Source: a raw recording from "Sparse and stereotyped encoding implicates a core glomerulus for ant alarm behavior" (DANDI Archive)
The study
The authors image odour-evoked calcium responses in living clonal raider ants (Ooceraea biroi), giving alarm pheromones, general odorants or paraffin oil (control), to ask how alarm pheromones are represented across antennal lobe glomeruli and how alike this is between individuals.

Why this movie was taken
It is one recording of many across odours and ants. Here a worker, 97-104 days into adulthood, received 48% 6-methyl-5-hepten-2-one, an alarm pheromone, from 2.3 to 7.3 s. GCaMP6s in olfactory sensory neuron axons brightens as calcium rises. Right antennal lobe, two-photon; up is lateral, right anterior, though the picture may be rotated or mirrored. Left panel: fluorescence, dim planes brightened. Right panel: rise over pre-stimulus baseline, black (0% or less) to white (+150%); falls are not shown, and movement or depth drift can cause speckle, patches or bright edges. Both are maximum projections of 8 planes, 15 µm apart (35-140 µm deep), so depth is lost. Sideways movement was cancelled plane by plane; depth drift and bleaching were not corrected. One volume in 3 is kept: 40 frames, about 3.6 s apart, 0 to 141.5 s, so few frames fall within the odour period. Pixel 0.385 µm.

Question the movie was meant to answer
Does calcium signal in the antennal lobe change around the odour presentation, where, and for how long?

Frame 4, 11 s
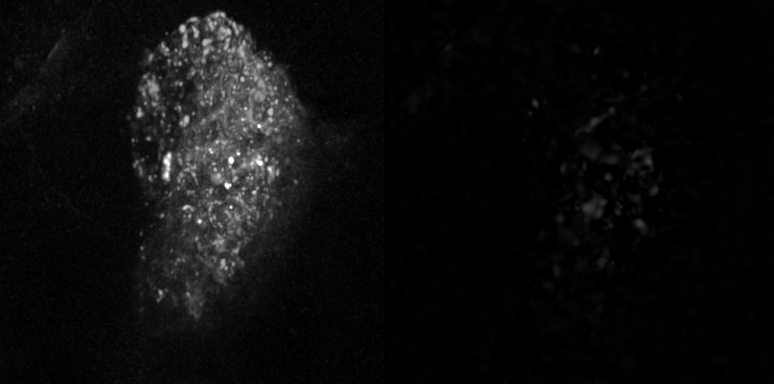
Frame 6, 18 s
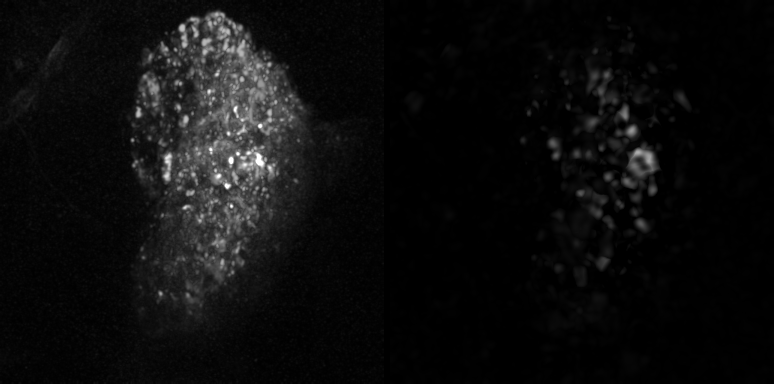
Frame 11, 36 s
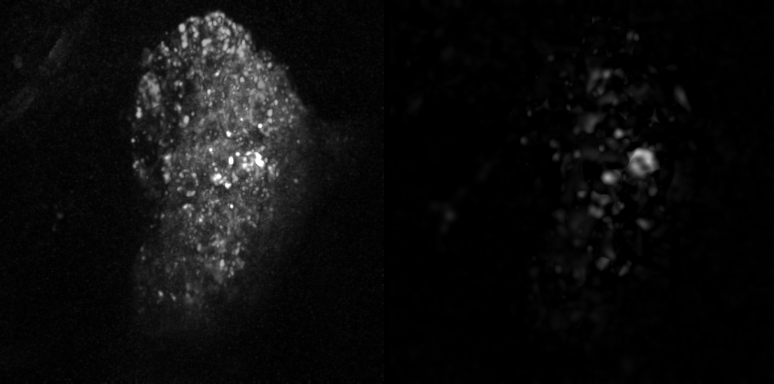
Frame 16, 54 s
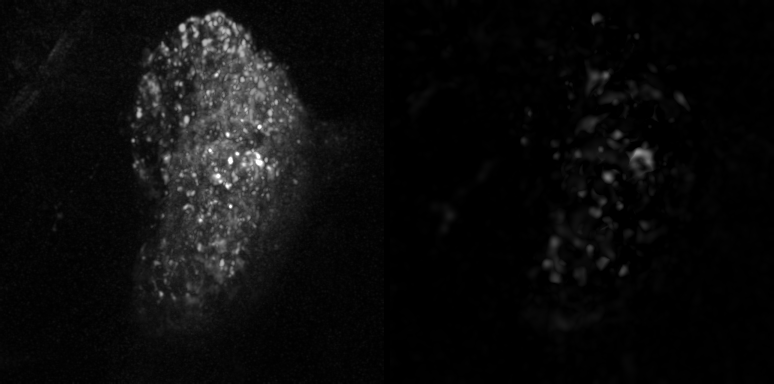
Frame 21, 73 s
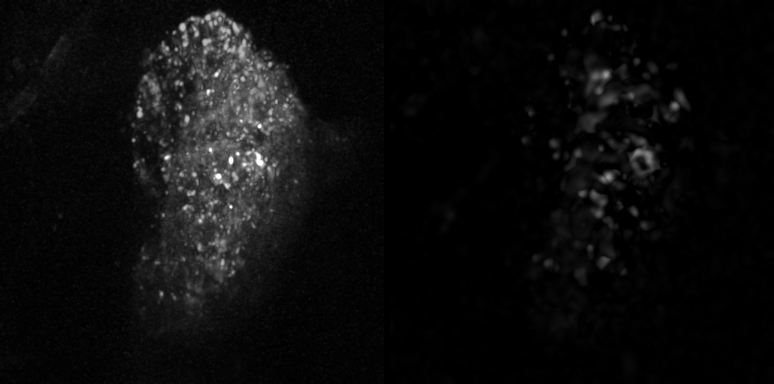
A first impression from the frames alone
One glomerulus-sized patch shows a calcium-like rise that takes about two minutes to recover. Seen: the patch emerges at 11 s, grows to about 76% at 33 s, falls to about 40% by 54 s, fluctuates, and is near 10-12% at 138-142 s, while many other rises stay. Known: GCaMP6s decays far faster than this. Inference: sensory terminals of one receptor class may keep firing or keep calcium long after 6-methyl-5-hepten-2-one stops, which could prolong an alarm signal. A similar patch in a second trial of this ant supports it. The depth shift at 7-11 s and the near-loss of the ring at 94 s argue that displacement contributes.

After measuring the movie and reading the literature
One smell-map unit responds slowly, outlasting the odour
In two of two recordings from one ant, a single unit-sized patch of the brain's smell map brightened mostly after a 5-second puff of an alarm chemical had ended and stayed bright beyond 40 seconds, but how much of that duration is the nerve cells, lingering odour or brain movement has not been tested.

Each glomerulus of the ant antennal lobe collects sensory axons, in principle of one receptor type. Does one go on signalling long after an alarm chemical stops? The deciding tests (depth-registered single planes, paraffin oil, equal concentrations, odour measured at the antenna) could not be run on these movies, so the cause of the duration is untested.

The ring is there. In the main movie it is at background at 7.3 s, appears at 11 s, peaks at 68% at 33 s, passes below half at 54 s, fluctuates, and is indistinguishable from tissue by 138-142 s. Raw fluorescence relative to neighbours agrees, so bleaching and display do not explain it. The fitted decay constant is 64 +/- 28 s. Only this one recording is long enough to see recovery.

Depth drift is a serious rival. The view is a maximum over eight planes, so a depth shift could make a patch. In the second trial the ring tracks the drift index (r -0.95) and drops when the lobe moves back, with little hysteresis; anatomy predicts 82-92% of its variance. The dip at 94 s is displacement. Against drift as the whole story, frames with matching surroundings differ: second trial 8 and 13, r 0.96, ratio 1.53 and 2.19; main 26 and 38, r 0.96, 2.26 and 1.78. With 4-methyl-3-hexanol the same ant's lobe drifts as much without a ring, though position was mapped imprecisely.

The slow rise appears in 2 of 2 trials of this ant; the second peaks at 27 s and is at 72% at 47 s. In 1 of 2 other ants a patch at a similar position rises from 6 to 13-29 s and returns by 47 s, unlike 200 neighbouring discs, but it was picked by eye and its dF/F panel shows it poorly. The other ant is unclear. The 4-methyl-3-hexanol glomerulus peaks at 11 s and is below half at 25 s, so the indicator alone does not impose the duration.

Lingering odour remains open: the slow trial used 48% odorant, the faster one 3%. A sensitive receptor following a fading trail, odorant held in the antenna, slow ligand release or retained calcium would look alike. Fly Or42b neurons fire for minutes after half a second of certain odorants, so the kind of phenomenon is known; what is left as new is this odour and animal. An alarm-prolonging role is speculation.

The source paper could not be opened and may plot these traces; the extended recording hints that the authors saw long responses.

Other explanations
(a) The whole ring is depth displacement bringing brighter tissue into the sampled planes: about 15%. For: every item under AGAINST. The movies show the maximum over 8 planes 15 µm apart, one volume in 3 in the main movie, with baseline from two volumes; the projection and this baseline can make a patch or ring from a depth shift, and matched surroundings in a projection do not prove matched depth at the ring. Against: matched-frame pairs; ring variance and residual exceed 60 other discs (sd 0.139 vs max 0.127 main, 0.179 vs 0.086 second trial; residual 0.060 vs 0.043 and 0.051 vs 0.031); no ring with the other odour despite drift.
(b) Real response, but odorant lingers in tubing, air or antenna for most of the duration: about 35-40%. For: 48% against 3% for the faster odour; no odour measurement; a sensitive receptor would follow a fading trail. Against, weakly: slow onset, and one faster patch in another ant under the same odour.
(c) GCaMP6s decay alone: <3%; another glomerulus of the same ant is below half by 25 s.
(d) Bleaching, saturation or display: <2%; raw fluorescence relative to neighbours shows the same course, no clipping in the main ring. In the second trial up to 13% of ring pixels clip, so its peak is an underestimate.
(e) Spontaneous activity: about 3%, since timing repeats in 2 of 2 trials.

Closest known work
Nearest: PMC4735300 (opened passages). Drosophila Or42b neurons fire for minutes after a 0.5 s pulse (methyl 2-propenoate; nearly 220 s for methyl propionate), specific to receptor and odorant. Same: brief odour, minutes-long activity in one receptor class, other responses short. Differs: spikes in the fly antenna, fast onset, not an alarm pheromone. It cites an earlier fly paper on 'supersustained' responses (not opened). Left as new: only the case, i.e. this odour, ant axon terminals, slow onset, in one ant clearly.
PMC11265976 (opened): same species and method; in old ants the PGb response to 3-hexanone declines more slowly than in young ants. Differs: other odour, AUC over frames 6-40, no minute-scale decay in the text read.
PMC5960692 (opened, passages): odour-specific post-odour calcium in fly receptor axons. Differs: fly, general odorants.
PMC9941220 (opened, passages): alarm behaviour of this ant over minutes; no neural data in the passages read.
PMC3499765 (abstract only): fly sensory-neuron dynamics depend on receptor type.

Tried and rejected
First disc was misplaced 17 px from the ring (only 26%); recentred in a check. First positions in the other two ants were 34 px off and corrected from the raw images, so those patches were chosen after seeing the data, and '0 of 200' is not corrected for that choice. Matching main frames to second-trial frames by anatomy failed (best local r 0.70-0.82). The 4-methyl-3-hexanol movie was mapped with first-frame r of only 0.53, so the ring could have been missed by a depth difference. Anatomy regression did not separate ring from drift: high R2 (0.82, 0.92) goes against calcium, larger residual than other discs goes for it. In rec_15997545 the patch at (133,233) rises about 10-30% and stays up: not counted. The faster patch in rec_15992496 lies where frames move: suggestive only.

